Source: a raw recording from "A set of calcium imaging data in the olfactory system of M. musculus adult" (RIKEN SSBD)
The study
In vivo two-photon GCaMP imaging of the adult mouse olfactory system, from sensory neurons to mitral/tufted cells, comparing activity during nasal airflow and during odors at several dilutions.

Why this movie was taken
It is one trial of a concentration series (acetophenone, guaiacol, blanks), not chosen for its content. A living, tracheotomized mouse gets artificial sniffs, one per 0.6 s (inferred). GCaMP3 brightens when calcium rises; the signal is thought to come from mitral/tufted dendrites in glomeruli (inferred). Both panels show the same 505 x 24 µm strip, apparently 0.66 µm per displayed pixel. Top: fluorescence, gray, fixed contrast, lightly smoothed. Bottom: dF/F against the mean of 48-53 s, 4 µm blur: black no change, red +30%, yellow +80%, white +150% or more, blue -25%, cyan -50%. The 198 frames, 0.111 s apart, each average 3 scans and cover 48.0-69.8 s of a 73 s recording. Odor identity and dilution are inferred from the file label. Odor onset, about 55 s, is inferred from other trials; its end and the sniff times are not given. Motion, bleaching and detector offset are uncorrected, so slow drifts or shifts can mimic dF/F changes.

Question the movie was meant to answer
Does calcium along this strip change around the inferred odor time, and if so where, when and in which direction?

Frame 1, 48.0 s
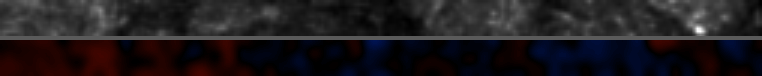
The strip probably crosses several glomeruli of the olfactory bulb, where sensory axons carrying one type of odorant receptor excite the apical dendrites of mitral and tufted cells. These cells send the bulb's output to cortex, while periglomerular and short-axon cells inhibit them and the sensory terminals, so an odor can raise calcium in one glomerulus and lower it in another. GCaMP3 reports calcium entering the dendrites during synaptic drive and spiking, with a lag and slow decay that smooth fast activity. Airflow alone can also drive sensory neurons, so artificial sniffs may maintain a rhythmic baseline; the trial asks what the odor, expected near 55 s, adds or removes.

About 7 s before that, the network appears to be near its resting state. Textured, brighter neuropil lies in patches, probably glomerular dendritic tufts, separated by dimmer tissue. Calcium is modestly above the reference mean in the patches at one end and slightly below it in parts of the rest. This could reflect sniff phase, spontaneous activity, noise or drift, which one frame cannot separate. The brightest spot, roughly 8 µm across, shows almost no dF/F change, so its brightness is standing fluorescence, perhaps from a small soma or thick dendrite, rather than a transient response.

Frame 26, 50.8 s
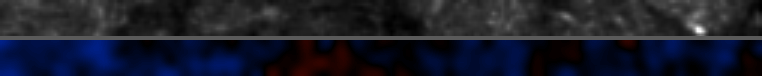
The dendritic tufts are probably being driven by airflow alone, with calcium rising and falling together in several glomeruli before any odor is expected. Calcium in the patch at one end, its neighbour and the patches toward the far end dips at 48.4 s, is above the mean at 49.3 and 49.9 s, and is slightly below it again at 50.8 s, all within roughly 20%. The two highs lie 0.6 s apart and the two lows 2.4 s, whole multiples of the presumed sniff interval. This fits mechanosensitive or background input through sensory axons at each sniff, though sniff times are unknown. The early elevation noted at 48.0 s fits the same phase, so it was probably part of this rhythm.

The dim middle tissue swings little, and sometimes oppositely, so participation seems patchy, although detector offset can shrink dF/F there. Dendrites and the bright spot hold position, arguing against sideways motion; pulsatile focus shifts remain possible. Later odor effects must exceed this oscillation.

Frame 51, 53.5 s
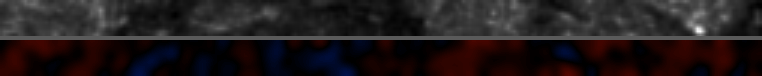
The glomeruli probably continue to follow airflow, with calcium entering the mitral and tufted tufts once per sniff and no sustained change before the expected odor. Calcium in the end patch goes from about -8% at 50.8 s to +7% at 51.1 s, and later peaks near 51.7, 52.3, 52.9 and 53.5 s, with lows between them. The interval is 0.6 s, the presumed sniff, and region averages stay within about 12% of the reference. So regular a rhythm favours sniff-locked input over spontaneous activity, although GCaMP3 smooths it and a pulsatile focus shift could share the period.

The glomeruli rise nearly together: at 51.1 s the end patch, the tissue around the bright spot and the zone beside it all peak in the same frame. That far tissue then stays raised a little longer, while the end patch falls first, a lag of roughly 0.05 s on average. Slightly different receptor inputs or local inhibition could set it; in other work tufted and mitral cells lock to different sniff phases (PMC7378796). The tissue around the bright spot also sits a few percent high around 52 s, a slow wander beneath the rhythm. Dendrites hold position throughout, so an odor response must outlast or exceed this fluctuation.

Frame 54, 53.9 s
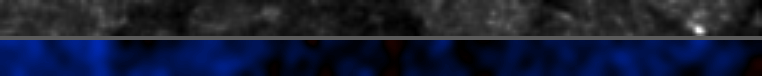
The mitral and tufted tufts are probably relaxing together between airflow-driven inputs, as dendritic calcium is cleared faster than it enters. Calcium goes from slightly raised at 53.5 s to below the reference mean across most of the strip by 53.8-53.9 s, deepest in the patch at the end away from the bright spot, at about -11%. The fall is staggered: this patch and its neighbour are already near or below the mean at 53.6 s, while the broad patch past the dim middle stays slightly high and only dips by a few percent by 53.8-53.9 s. The dim middle changes least.

The trough follows those at 52.6 and 53.2 s at one-sniff intervals and is no deeper than they are, so it fits the rhythm. Inhibition by periglomerular cells could deepen it. An early odor effect is unlikely about 1 s before the inferred onset, but that time is uncertain. Dendrites hold position; a brief focus shift could also dim many glomeruli together.

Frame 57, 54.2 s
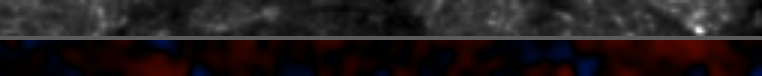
The mitral and tufted tufts are probably receiving the next airflow-driven input, with calcium entering the dendrites faster than it is cleared. The widespread trough at 53.9 s has mostly lifted by 54.0 s, and by 54.1 s calcium is slightly above the mean, by about 4% around the bright spot, with local highs near 10%, and by less in patches toward the opposite end. The end patch, which dipped deepest, is nearly back at the mean by 54.0 s, while its neighbour lags until 54.1 s. By 54.2 s the elevation persists mainly near the bright spot, and the dim middle and the broad patch beside it stay near the mean.

This high follows the one at 53.5 s by about 0.6 s, one presumed sniff. The quick rebound argues against lasting odor-driven inhibition and suggests the trough was part of the rhythm. Unequal rebounds fit glomeruli with different airflow sensitivity or local inhibition, although a brief focus shift reversing could contribute. The amplitude remains within the pre-odor range, so no odor response is evident yet.

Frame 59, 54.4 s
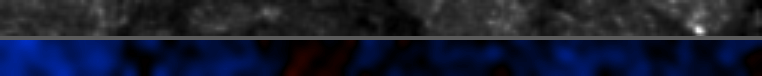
The mitral and tufted tufts probably enter the low phase of another airflow cycle, with dendritic calcium dropping across several glomeruli before the inferred odor time. Calcium is slightly raised around the bright spot at 54.2 s, yet is at or just below the reference mean along most of the strip one frame later. By 54.4 s the end patch away from the bright spot has fallen further, to about -12%, again the deepest dip, while part of the dim middle stays slightly raised. This trough follows the one at 53.8-53.9 s by about one presumed sniff, and the repeated pattern supports a rhythm rather than lasting odor-driven inhibition.

The fall is quick for GCaMP3, but it is small and has the same slope as the earlier cycles, so clearance of a modest calcium pulse can account for it. A breathing- or pulse-linked focus shift could add to it; the bright spot changes by only a few percent and the dim middle moves little or oppositely, so the strip does not simply dim as a whole.

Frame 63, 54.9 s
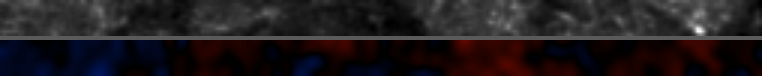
The mitral and tufted tufts probably go through one more airflow cycle, with calcium rising almost everywhere and then clearing first at one end. The 54.4 s trough is already shallower at 54.5 s. By 54.6-54.8 s calcium averages about 4-8% above the reference mean in the end patch, its neighbour, the broad patch past the dim middle and the tissue toward the bright spot. This high follows the one at 54.1 s by about one presumed sniff but recruits more glomeruli, including the broad patch that stayed near the mean then.

By 54.9 s the end patch is below the mean again, while the broad patch stays raised. The end patch also fell early before the 53.9 s trough, so it may run slightly ahead in phase, through its receptor input or local inhibition. A uniform brightness change would not produce that lag, though uneven focus shifts could. The amplitude remains within the pre-odor range, so no odor response is evident yet.

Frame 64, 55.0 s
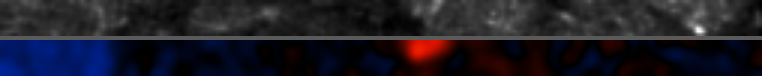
A small territory where the dim middle meets the broad patch may be starting a strong local response, with calcium entering dendrites or a juxtaglomerular cell there. Over roughly 28 µm, fluorescence goes from near the reference mean to about +30% in one frame, two to three times the earlier swings, while most other glomeruli slip back toward or slightly below the mean. The timing matches the inferred odor onset, but sensory transduction and synaptic relay take time, so odor would have to have arrived slightly earlier. The rise straddles the patch's steep brightness border and peaks on its dim side, so a slight local displacement could mimic it, although the bright spot and end-patch dendrites hold position. Persistence will decide.

The end patch drops to about -11%, about 0.6 s after its 54.4 s trough, which fits the airflow rhythm better than new odor-driven inhibition, though the dip now fills the patch more evenly.

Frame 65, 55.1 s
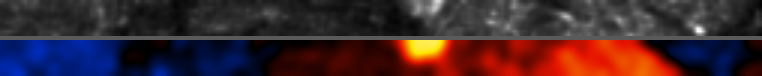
Odor-driven excitation is probably spreading across glomeruli, as sensory axons release glutamate onto mitral and tufted dendrites and calcium enters faster than it is cleared. The small territory beside the broad patch climbs from about +30% to about +90%, and one frame after it a region roughly 90 µm wide, about one glomerulus, jumps from near the mean to roughly +35-45%. The dendrites there brighten in place, and both rises far exceed the airflow swings. This weakens the displacement explanation in the 55.0 s note.

The larger territory ends at a sharp oblique edge just short of the bright spot, beyond which calcium stays slightly low, as expected if neighbouring glomeruli receive different receptor inputs. The one-frame lag may reflect receptor sensitivity or synaptic drive. Tissue between the two territories, and part of the dim middle, rises less, through weaker input or out-of-focus neuropil light.

The end patch sinks slightly further, to about -14%, one frame after its usual trough. That is barely outside its rhythmic range, so inhibition is unproven.

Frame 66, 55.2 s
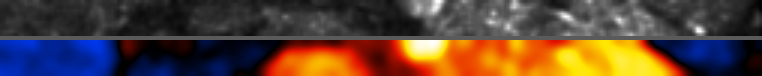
The odor-driven excitation is probably recruiting a third glomerulus while calcium keeps building in the first two. In the dim middle, a dome-shaped zone about 70 µm wide goes from near +7% to roughly +60% in one frame, and its faint dendrites brighten in place. The small territory meanwhile reaches about +130%, the large one roughly +70-90%, and the tissue between those two about +50%. Responses thus start in sequence over about 0.2 s, perhaps reflecting receptor sensitivity or input strength within one sniff.

A narrow weak gap separates the dome from the small territory, suggesting distinct glomeruli. The faint rise seen there at 55.1 s was probably the start of this response.

The large territory's oblique edge holds, with calcium beyond it slightly low. The end patch deepens to about -16%, sharply bounded from its neighbour. Two frames after its earlier troughs, at 53.2, 53.9 and 54.4 s, this patch was already above the mean; now, two frames after 55.0 s, it is still falling. The expected airflow rebound is therefore late or missing, a first hint of odor-linked suppression.

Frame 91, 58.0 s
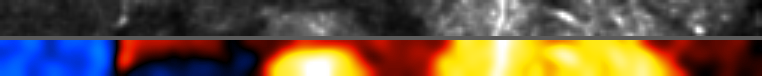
The odor response has probably become a sustained, sniff-modulated pattern of excitation beside one silenced glomerulus. Each sniff adds a calcium pulse: the broad patch and large territory peak every 0.6 s or so and sag between peaks, the broad patch swinging between about +90 and +135% and the large one between +90 and +120%. The dome's core reaches about +150%, the top of the measurable range, by 55.8 s and stays near it. The small territory instead peaks by 55.6 s and fades to about +20% by 58.0 s; in other work glutamate input to some glomeruli adapts this way across sniffs while input to others is sustained (PMC8059884).

Within the broad patch, a thin process, probably one dendrite, first rises with its surroundings, then pulls ahead from 55.6 s at the second odor-driven pulse and is at the measurable limit by 55.9 s. A process beside the end patch joins at the same pulse and reaches about +50% by 57.1 s.

The end patch settles at about -25% and loses nearly all its airflow rhythm while its neighbours pulse strongly. A shared focus shift would not spare it, so its airflow drive is probably suppressed, by weaker sensory input or by interneurons. Tissue around the bright spot dips to about -15%, then rises above the mean by 57.1 s in sniff-sized steps, suggesting delayed excitation.

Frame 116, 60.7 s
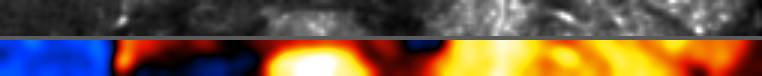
The odor response probably keeps riding on each sniff while its balance shifts slowly, adapting in some glomeruli and building in others. The large territory's sniff peaks decline from about +119% at 57.6 s to +87% at 60.6 s, and the broad patch's from about +136 to +104%. Within each cycle both lose a further 30-50%, so the large territory's low of about +58% at 60.3 s and its return to +87% at 60.6 s are one sniff, not a collapse and recovery. Receptor adaptation or growing inhibition could lower the peaks.

Tissue around the bright spot climbs the other way, its sniff peaks rising from about +27% at 57.7 s to about +49% at 60.1 s, while the spot itself follows only weakly. A small bright structure beside the spot builds to nearly +90%. This supports delayed excitation, perhaps from weaker receptor input that sums over sniffs or slow release from inhibition. The thin process stays at or near the top of the measurable range until about 59.5 s, then declines.

The dome stays near +130-150%, while the small territory slips slightly below the mean, consistent with curtailed drive or inhibition. The end patch stays near -25% with almost no sniff rhythm, reinforcing lasting suppression.

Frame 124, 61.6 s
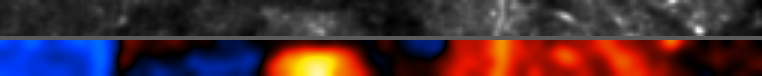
The excited glomeruli probably lose much of their drive together, as dendritic calcium clears faster than sensory input replaces it. Calcium dips at 60.9-61.0 s and recovers to another sniff peak at 61.1-61.3 s, about 0.6 s after the one at 60.6 s, so sniff modulation persists to here. It then falls past the usual trough by 61.5 s and further by 61.6 s: the large territory and broad patch reach roughly +25-30%, the thin process about +55%, and the dome's core, still the strongest, about +95%. Tissue around the bright spot, among the last recruited, returns nearly to the mean, perhaps because its drive is weaker.

The end patch stays near -20 to -23%, which argues against uniform dimming and suggests that its suppression outlasts this loss of excitation. Odor removal, a deep sniff trough or added inhibition could explain the fall; failure to rebound at the next sniff, due near 61.8 s, would favour odor ending. The early part of the fall is about as fast as the earlier falls between sniffs, so ordinary calcium clearance can account for it; what is new is that it goes much deeper.

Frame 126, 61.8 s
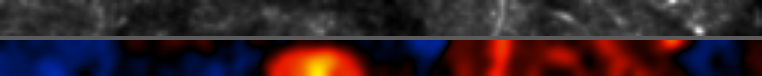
The odor response is probably unwinding in both directions: the excited glomeruli keep losing calcium while the suppressed one begins to recover. The end patch rises from about -23% through -17% to -9% in 0.2 s, filling in across its width. Over the same frames the dome's core falls to about +60-70%, the large territory and broad patch to roughly +10-13%, and the thin process to about +33%. Tissue around the bright spot slips slightly below the mean. These opposite changes argue against uniform dimming and fit odor-driven input ending, which would withdraw sensory excitation and any suppression that the odor imposed.

The excited glomeruli show no rebound yet, though one is due about now after the sniff peaks at 60.6 and 61.2 s. The end patch's rise falls where its pre-odor rhythm predicts an airflow peak, near 61.9 s, so it may combine lifting suppression with a restored airflow response. Its suppression outlasted the excitation by only a few tenths of a second.

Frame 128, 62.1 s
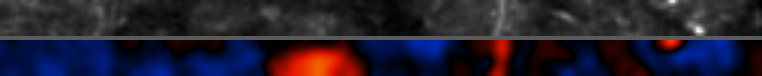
The excited glomeruli probably receive little new sensory input now, so their mitral and tufted dendrites keep clearing calcium. The dome's core falls to about +40-45%, less than half its 61.6 s level. The fall since 61.3 s has a time constant near 0.6 s, which fits GCaMP3 decay without much fresh drive. The large territory and broad patch come down to near the reference mean, with pockets slightly below it, perhaps from lingering inhibition or the low phase of airflow.

The rebound due around 61.8-61.9 s has not appeared in these glomeruli, which favours odor ending over a deep sniff trough, though sniff times remain unknown. The thin process stays near +20-25%, and a small bright structure beside the bright spot also stays raised, so individual cells probably clear calcium more slowly than the surrounding neuropil, or are still driven.

The end patch behaves differently. It crests at about -5% at 61.9 s, when its old rhythm predicts an airflow peak, and then sinks to about -8%. Its airflow response has therefore probably returned within about one sniff of the collapse, riding on a level that is still slightly low.

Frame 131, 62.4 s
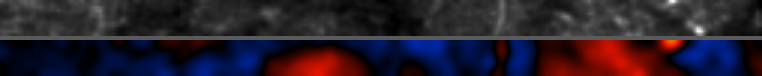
The large territory is probably being driven again, with calcium entering its mitral and tufted dendrites while the other excited cells keep clearing. From near the mean at 62.2 s it rises slightly by 62.3 s, then to an average of about +16%, and about +25% in its core, by 62.4 s. The dendrites brighten in place, and the rise stops at the oblique edge that bounded the odor response, so it probably belongs to the same glomerulus. Meanwhile the dome's core falls to about +25% and the thin process to about +5-10%, which argues against a uniform focus shift.

The timing suits an airflow input, one sniff after the rebound that failed near 61.8-61.9 s. The rise is larger than any of this glomerulus's pre-odor swings, which stayed within about 12%, so residual odor, heightened excitability or release from inhibition probably adds to airflow.

The end patch dips to about -13%, then nears the mean by 62.4 s, as its airflow cycle continues and its suppression largely lifts.

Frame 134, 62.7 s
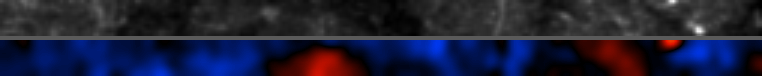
The glomeruli probably return to the airflow rhythm, each input now brief and followed by calcium clearance. The large territory's mitral and tufted dendrites hold about +15%, with +22% in the core, through 62.5 s, then fall to roughly +5-10% by 62.7 s. Its rise noted at 62.4 s was thus short-lived, favouring a single sniff-driven input over renewed sustained drive, though residual odor could still enlarge it.

The end patch goes slightly above the mean at 62.5 s, in step with the large territory, then slips back to about -8% by 62.7 s. This crest comes 0.6 s after the one at 61.9 s and is the first to pass the mean since the odor began, supporting release from suppression.

The dome's core barely declines, staying near +20%, so weak continuing input or the sniff probably offsets clearance. The thin process reaches the mean, while the small structure beside the bright spot stays near +30%, fitting slower clearance or persistent drive. Much of the remaining tissue sits at -10 to -20%, through a sniff trough, lingering inhibition or baseline drift.

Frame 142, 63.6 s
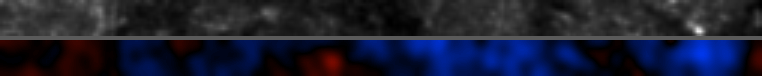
The end patch has probably regained its airflow rhythm, while several other territories stay depressed after the odor. Its mitral and tufted calcium falls to about -11% at 62.8 s, rises to about +4% across its width at 63.0-63.1 s, sinks below the mean by 63.4-63.5 s and rises again at 63.6 s. With the 61.9 and 62.5 s highs, these crests lie about 0.6 s apart and keep the pre-odor timing, strengthening the case for release from suppression. The large territory also rises again at 63.0 s, to about +11%, with +17% in the core, but settles near the mean and has not joined the latest upswing.

The broad patch and small territory hold near -10 and -16%, with almost no sniff rhythm, and tissue around the bright spot deepens to about -15%. The 62.7 s suggestion of a sniff trough therefore no longer suffices there; sensory adaptation, lingering inhibition or baseline drift is likelier. The dome's core shrinks to roughly +10%, and the small structure beside the bright spot loses its elevation by 63.5 s, consistent with slower calcium clearance rather than lasting drive.

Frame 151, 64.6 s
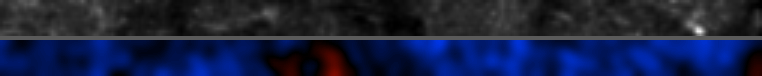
The end patch probably receives airflow-driven input at each sniff again, while most odor-excited glomeruli stay depressed. Its mitral and tufted calcium peaks near +6% at 63.7 s, drops to about -11% by 64.0 s, peaks again at 64.2-64.4 s and falls to about -8% by 64.6 s. The highs and lows each recur after about 0.6 s, and the swing is as large as before the odor, extending the rhythm that returned after suppression.

Tissue around the bright spot is near -18% at 63.9 s, rises to about -7% as the end patch peaks, then sinks again. Its depression, described earlier as deepening, therefore carries a rhythm of its own.

The broad patch and large territory stay at about -10% and have almost lost the airflow rhythm they showed before the odor. A focus shift shared along the strip would still modulate them, so this selective loss favours a neural cause for the rhythm elsewhere. Sensory neurons adapted by the odor, or lingering inhibition, could leave these glomeruli deaf to airflow; slow local drift could add to the low level. The dome's core barely declines from about +10%, so weak residual drive or drift now seems likelier than clearance alone.

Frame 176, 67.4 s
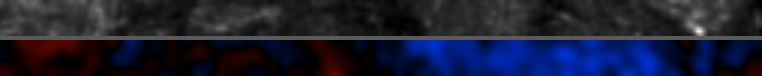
The bulb probably settles into two post-odor states: glomeruli at the suppressed end follow airflow again, while several odor-excited ones remain depressed and nearly unresponsive to it. Mitral and tufted calcium in the end patch crests every 0.6 s, at about 64.9, 65.5, 66.1, 66.7 and 67.3 s, each time at about +5 to +7%, and sinks to about -5 to -8% in between. Its neighbour follows from a slightly lower level.

The broad patch, small territory and large territory stay at about -11, -16 and -14%, with almost none of their former sniff rhythm, and the large one is still sinking by a few percent. Tissue around the bright spot, which had been sinking with them, instead recovers unevenly toward the mean and keeps its rhythm. Loss confined to particular glomeruli argues against uniform bleaching and fits sensory adaptation or lingering inhibition; after much longer odor exposure, reduced glomerular responses have been traced to the sensory neurons rather than to the bulb (PMC4585128). Local focus drift could still lower the level, and the large territory's slow sinking hints at some. Strong excitation alone does not predict depression: the dome, among the strongest responders, never undershoots, keeping a narrow strip near +10%.

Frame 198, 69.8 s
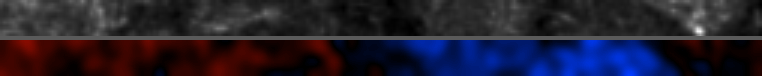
The bulb probably ends the trial still split, with airflow driving one group of glomeruli while odor-excited ones stay depressed some 8 s after the response collapsed. Mitral and tufted calcium in the end patch crests at about 67.9, 68.5, 69.1 and 69.7 s, at +8 to +10%, with lows of about -7 to -10% at 67.6, 68.2, 68.8 and 69.4 s. Every sniff is thus represented, with the timing and size the rhythm had before the odor. Its neighbour increasingly joins these highs.

The broad patch holds near -10% and the large territory sinks to about -16%, both with almost no sniff rhythm. The flat rhythm fits sensory adaptation or lingering inhibition. The steady deepening in the large territory, so long after the odor, is not what fading inhibition would do, so slow local focus drift may contribute to its level. Tissue around the bright spot still follows the sniffs, with lows near -10 to -14%, and rises above the mean only at 69.5-69.8 s, so lasting recovery is unproven.

A narrow strip of the dome's core holds near +7-10% even during the shared lows. That persistence favours weak residual drive or baseline drift over slow calcium clearance.

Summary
Olfactory sensory axons excite mitral and tufted dendrites in glomeruli, while local interneurons restrain them. GCaMP3 reports the resulting dendritic calcium. From 48 to 54.9 s, calcium rose and fell by up to about 12% in several glomeruli, nearly in unison and every 0.60 s, probably driven by airflow at each artificial sniff. From 55.0 to 55.2 s, three territories brightened in sequence: a small one, a large one, then a dome in the dim middle. The small territory peaked by 55.6 s and faded, whereas the dome stayed near +150%, the top of the measurable range. The broad and large territories pulsed strongly with each sniff, and their peaks declined after about 57.6 s. Tissue around the bright spot rose above the mean from about 57 s and built to nearly +50% by 60 s. Meanwhile the end patch fell to about -25% and lost its rhythm, from swings of ±8% to ±1%. Excitation collapsed after a last sniff peak at 61.2 s, and the end patch began recovering by 61.7-61.8 s, suggesting that odor ended. Its rhythm returned with its old timing and size, but the broad and large territories stayed about 10-17% below reference to 69.8 s with almost no sniff rhythm.

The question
Yes, calcium changes near the inferred odor time, and in both directions. Excitation starts at 55.0 s, fills much of the strip from the dome to the large territory, and far exceeds the earlier swings. The end patch is lowered over the same period; because it already dipped to about -12% before odor, the duration of the fall and the lost rhythm are the evidence. In a blank trial of the same series the end patch keeps its level and its ±8% rhythm and the three territories do not respond, while acetophenone at 1:100 and 1:8100 reproduces the excitation, its order and the end patch's suppression. The blank is not silent: between about 57 and 62.5 s the end patch's neighbour rises by about 20% and tissue around the bright spot falls by about 13%, so changes of that size in those two regions should not be credited to odor. Odor and sniff times are inferred, and focus drift is uncorrected.

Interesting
1. The end patch lost its airflow rhythm during the odor and regained it within about one sniff of the collapse, while neighbours pulsed throughout. A focus shift shared along the strip would not do this. Lateral inhibition could have blocked its airflow response, or its sensory input could have fallen; in other work, suppressed mitral and tufted calcium nearly always came with reduced glutamate input (PMC8059884). Confidence is fairly high for the suppression and low for the cause. Imaging sensory axon calcium or glutamate, and blocking GABA receptors locally, would separate these.

2. The broad and large territories stayed low and nearly deaf to airflow for some 8 s after the odor, though both follow sniffs throughout the blank. The dome, among the strongest responders, did not undershoot, but it barely followed airflow before. Glomerulus-specific sensory adaptation or lingering inhibition could explain this. Confidence is moderate for the lost rhythm and lower for the level, since the large territory kept sinking slowly, as drift would. A static second fluorophore and longer recordings would test it.

3. Glomeruli differed in time course: the small territory was brief, the dome sustained and the tissue around the bright spot late and stepwise, while one thin process in the broad patch pulled ahead of its surroundings at the second odor-driven pulse. Receptor sensitivity, inhibition and cell type could each contribute. Confidence is fairly high for the differences and low for the cause. Recorded sniffs, plus sparse mitral or tufted labelling, would help.

